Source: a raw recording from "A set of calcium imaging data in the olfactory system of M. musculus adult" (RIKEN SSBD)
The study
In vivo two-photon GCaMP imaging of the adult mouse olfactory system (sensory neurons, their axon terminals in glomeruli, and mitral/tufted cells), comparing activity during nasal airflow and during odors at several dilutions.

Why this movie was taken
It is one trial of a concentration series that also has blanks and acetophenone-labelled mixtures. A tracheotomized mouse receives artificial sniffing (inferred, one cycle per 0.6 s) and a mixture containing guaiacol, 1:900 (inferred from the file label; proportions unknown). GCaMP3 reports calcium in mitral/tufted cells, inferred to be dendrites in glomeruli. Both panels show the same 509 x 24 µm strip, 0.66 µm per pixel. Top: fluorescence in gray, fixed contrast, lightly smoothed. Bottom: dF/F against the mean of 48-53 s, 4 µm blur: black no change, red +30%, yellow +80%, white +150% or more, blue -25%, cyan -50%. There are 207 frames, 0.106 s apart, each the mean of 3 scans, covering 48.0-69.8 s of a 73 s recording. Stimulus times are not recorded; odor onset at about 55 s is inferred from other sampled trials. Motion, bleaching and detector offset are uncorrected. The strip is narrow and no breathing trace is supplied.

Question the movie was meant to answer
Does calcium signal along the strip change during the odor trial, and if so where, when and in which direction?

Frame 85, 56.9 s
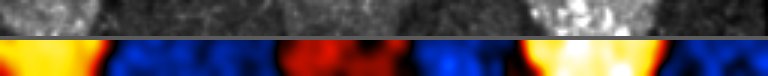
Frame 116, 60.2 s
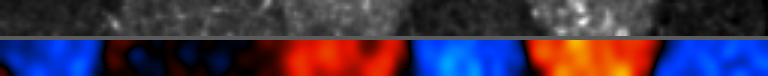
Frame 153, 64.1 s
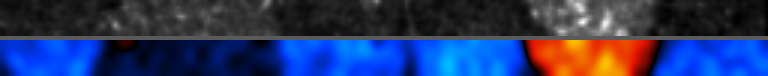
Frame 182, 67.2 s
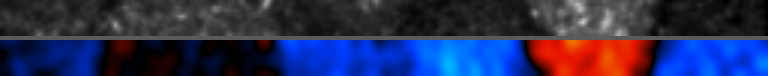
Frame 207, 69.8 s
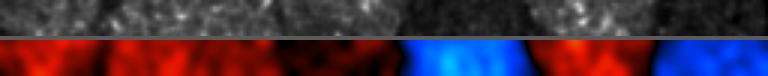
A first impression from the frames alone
Odor retimes two glomeruli in opposite directions within the sniff. Seen, by the measurements in the notes: the neighbours keep their phase; the middle moves from about 0.06 s behind them to about 0.1 s ahead and returns after odor, while the strong territory goes from in step to nearly 0.2 s behind and stays there. Two other odor trials repeat both shifts during odor and the blank does not. Inference: odor may change the latency of sensory input, the timing of inhibition, or which output cells dominate. In established work tufted cells fire earlier in the sniff than mitral cells, so a change in their mix could advance a glomerulus. Slow GCaMP3 decay and large calcium loads could delay the strong territory's peaks without a change in firing.

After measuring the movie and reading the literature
Odor shifts two glomeruli oppositely within the sniff
In one mouse, odor made the sniff-locked calcium signal of one glomerulus-like patch peak earlier in each sniff and that of another peak later, in 4 of 4 odor trials and not in the 1 blank, an effect that the likely source paper already has as its main result.

What cannot be tested comes first: there is no airflow trace, no cell identity, a slow indicator and one mouse. The timing change is seen; its cause is not.

Mitral and tufted cells in this strip pulse with each artificial sniff even without odor. Each glomerulus-like territory has its own place in the cycle: the middle one (T3) peaks about 0.06 s after its left neighbour (T2), the strongly driven one (T5) about in step. In odor, T3 peaks about 0.09 s before T2 and T5 about 0.17 s after it. Both shifts occur in 4 of 4 odor trials and 0 of 1 blank, and do not depend on T2 as reference. They hold across each territory, in its centre, and in peaks and troughs. Motion is too small, and averaging three scans still leaves nearly six samples per sniff.

Slow indicator decay is a poor full cause: a linear decay adds at most a quarter cycle, T3 moves the other way, and signs survive extreme decay differences. Nonlinear kinetics were not modelled. Shift size does correlate with amplitude change (rho 0.47), but T1 rebounds four- to fivefold with almost no shift in two trials, and T5 is late near its starting amplitude in two.

Two claims of the first reader need narrowing. Only T2 is a steady neighbour, since T4 nearly stops oscillating. And T5 does not simply stay late: its delay halves by the end in G8100 and begins to shrink in G900.

The best account is phase coding: airflow drives a rhythm, and odor input with a glomerulus-specific latency, shaped by inhibition, outweighs it. T3's rhythm falls to noise at odor's end and regrows near its old phase in 4 of 4 trials, which suits two exchanged drives. The slow drifts during odor suit that less well.

This is very likely what the movies were made to show. The inferred source, Iwata, Kiyonari and Imai 2017, is titled "Mechanosensory-based phase coding of odor identity in the olfactory bulb". I could not open it. The nearest paper I opened, PMC12506969, summarizes it: airflow oscillations keep their phase across flow rates, and odors shift it. Mitral phase advance and odorant-specific sensory latencies are also in print.

What may remain is small: T5's delay outlasts the inferred odor period by 7 s or more in 4 of 4 trials. Lingering odor would explain it, and the unread source may already show it.

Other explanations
1. Slow GCaMP3 decay or calcium load (about 5% as full cause). For: T5's amplitude rises 2.5-7.7 times, and in G8100 its delay lessens as it dims. Against: one linear exponential decay adds at most 0.150 s in total, and only 0.054 s between tau 0.15 s and infinite. T3 moves earlier. Signs survive extreme decay differences in 4 of 4 trials: T3 -0.025 or earlier, T5 +0.051 or later. Size can be biased. Equal-tau deconvolution cannot discriminate and changed nothing. Nonlinear indicator kinetics were not modelled.

2. Shift follows amplitude or brightness (under 5% as sole cause). For: |shift| correlates with amplitude ratio (rho 0.47, p 0.008, 30 non-independent points). Against: T1 after odor has 4.0-5.5 times its amplitude in A300/A900 but moves only -0.017 and -0.002 s (2 cases). T5 is still late near starting amplitude and brightness in 2 of 4 trials: G8100 at 66.4-68.2 s (1.4 and 1.1 times; +0.176 s) and A900 at 68-69.9 s (0.85 and 1.03 times; +0.119 s).

3. Tufted/mitral mix or timing of inhibition (about 30% for a contribution). Mitral phase advance is known and suits T3; T5's delay is less simple. Untested.

4. Motion, blur, clipping, display (under 2%). Checks.

5. Projection, averaging, excerpting (under 3%). Three-scan averaging samples 5.7 times per sniff. Only 7.77, 11.1 Hz or faster signals alias to 1.668 Hz, and 7.77 Hz keeps 0.20 of its amplitude. A heartbeat alias would have to match the sniff rate exactly with stable phase in 5 of 5 movies. The blank was processed alike. Excerpting hides return after 69.8 s.

6. Flow change at valve switching (under 5%). The blank has a transient at about 55 s and a drop at about 61 s, so flow probably changes, but T3 and T5 phases barely do.

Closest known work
- Nearest opened: PMC12506969 (passages). Summarizes odor-evoked phase shifts of airflow-driven mitral/tufted oscillations; its own data are on airflow discrimination. What is left: opposite signs in two nearby territories and a delay outlasting the inferred odor, either of which the unread source may show.
- Iwata et al. 2017, Neuron (no PMC id, not opened): same effect by these summaries.
- PMC7378796 (passages): putative mitral cells phase-advance with odor; sniff-locking in GCaMP6f. Differs: no opposite-shift glomeruli in the passages read.
- PMC8059884 (passages): sensory latencies are glomerulus- and odorant-specific; a candidate cause. Differs: glutamate imaging.
- PMC6597857 (abstract and one passage): diverse inhalation-linked dynamics across bulb cell types. Differs: single inhalations.
- PMC13116878 (passages): cites Iwata for airflow responses in about 50% (axons) and 80% (mitral dendrites) of glomeruli.

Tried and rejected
- Artefacts: repeated frames, clipping, sniff-locked motion, monotone nonlinearity, edge bleed, temporal aliasing.
- Decay and amplitude alone as full causes.
- My own earlier wordings: that T5 does not return at all, and that T3 surely does not rotate back; a check narrowed the first, and phase is unreadable during T3's collapse.
- T4 and T6 as references in odor: too little rhythm.
- Failures: a motion script stopped on an argument, rerun; a check output was cut, missing part rerun in a check.
- Not done: within-frame line timing and nonlinear GCaMP3 models; motion was not measured in G8100, A900 or the blank.

